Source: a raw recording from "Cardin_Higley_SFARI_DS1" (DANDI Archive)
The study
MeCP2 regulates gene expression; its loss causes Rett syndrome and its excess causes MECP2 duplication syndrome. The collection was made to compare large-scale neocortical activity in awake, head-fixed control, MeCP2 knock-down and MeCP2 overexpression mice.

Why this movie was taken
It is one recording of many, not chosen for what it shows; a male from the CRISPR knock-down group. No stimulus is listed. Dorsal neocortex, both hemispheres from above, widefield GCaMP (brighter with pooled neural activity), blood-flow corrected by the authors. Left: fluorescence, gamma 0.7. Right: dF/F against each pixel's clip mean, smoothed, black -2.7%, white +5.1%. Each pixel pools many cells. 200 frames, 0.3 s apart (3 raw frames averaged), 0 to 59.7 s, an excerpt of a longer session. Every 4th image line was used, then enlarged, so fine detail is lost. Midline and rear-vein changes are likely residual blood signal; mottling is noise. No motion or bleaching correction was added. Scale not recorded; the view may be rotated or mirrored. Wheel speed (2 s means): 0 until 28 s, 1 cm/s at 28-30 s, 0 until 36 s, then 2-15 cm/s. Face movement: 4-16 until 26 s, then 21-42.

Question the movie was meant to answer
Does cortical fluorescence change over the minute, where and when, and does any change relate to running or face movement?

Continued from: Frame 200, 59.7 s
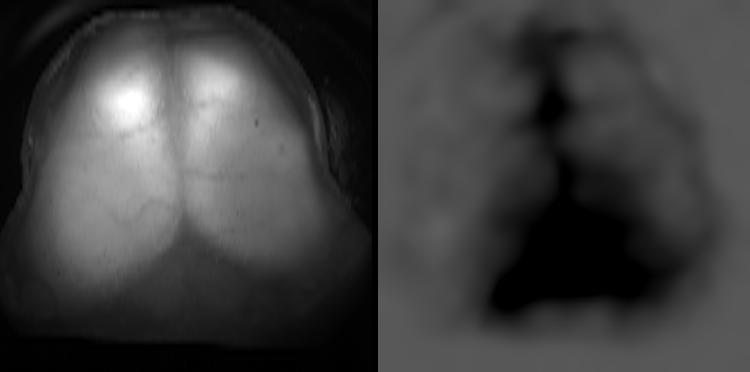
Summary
Cortical neurons in both hemispheres share callosal, thalamic and neuromodulatory inputs. When many fire together, calcium enters them and GCaMP brightens across large areas. This MeCP2 knock-down mouse kept such activity fluctuating throughout the minute.

At rest (0-26 s), shared dips alternated with brief posterior-medial activations (2.7, 8.4, 21.9, 24.0 s) and with lateral or anterolateral patches on both sides (5.7, 13.8, 16.8, 21.3 s). As face movement rose, a broad burst began at 27.0-27.3 s, peaked at 27.9-28.2 s around a small wheel movement, and had fallen below average by 30.0 s. Running onset brought another burst (37.2-38.4 s), back near average by 39.0 s during the fastest running. During continued running, probable visual cortex was activated briefly (43.5, 46.5 s), posterior cortex dipped at 48.0 s and central cortex at 53.7 s.

Shared drive probably rose at movement onsets and then waned or adapted. Large venous swings, including the spreading deficit at 59.4-59.7 s, show that blood signal or brain movement contaminates medial cortex.

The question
Partly answered. Cortical fluorescence clearly changes over the minute, usually by 1-3% and in both hemispheres, with medial peaks of about 4-5%. The two broadest bursts fall near movement onsets: 27.3-28.2 s, with rising face movement and a small wheel turn, and 37.2-38.4 s, with running. Cortex is also higher on average during the running period (about 0.6% above the clip mean from 36 s) than at rest (about 0.7% below). Another session of this mouse was likewise lower whenever the wheel stopped. The difference is smallest in lateral cortex and largest beside the sinus, so blood signal probably inflates it.

The moment-to-moment relation is loose. Once the face is active, its 2 s level hardly predicts cortex; cortex falls below average at 30.6 s with the face active and at 41.1-42.0 s during running, while smaller swings occur at rest. Two-second behaviour averages, few onsets and simultaneous venous changes prevent firm timing or causal claims. One animal cannot show an MeCP2 effect.

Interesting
1. Opposing maps occurred at rest: posterior-medial activation with low frontal cortex (2.7, 8.4, 21.9 s) and lateral patches with low posterior cortex (13.8, 16.8 s), swapping within 0.6 s at 21.3-21.9 s. Cortex may switch between network states, or brief whisker twitches may trigger them. I am fairly sure of the patterns and unsure of their cause. Longer rest recordings, with fast face video and clustering of activity maps, could test this.

2. Posterior activation during running came as short pulses, starting or remaining stronger in one hemisphere (43.5, 46.5 s). Gait, eye movement or fluctuating arousal could pace it. Confidence is moderate for the pulses and low for the asymmetry. Pupil, eye and paw tracking, with running in darkness, would separate these causes.

3. The sinus and venous confluence mostly rose and fell with the cortex, without the delay expected of a blood response, yet sometimes reversed by several percent in 0.3-0.6 s (27.3, 37.2, 44.4 s) with no visible sideways vessel shift. Imperfect blood correction, out-of-plane movement or scattered cortical light could each contribute. I am fairly sure much of this is non-neuronal. The raw reference channel and calcium-insensitive GFP mice would test it.

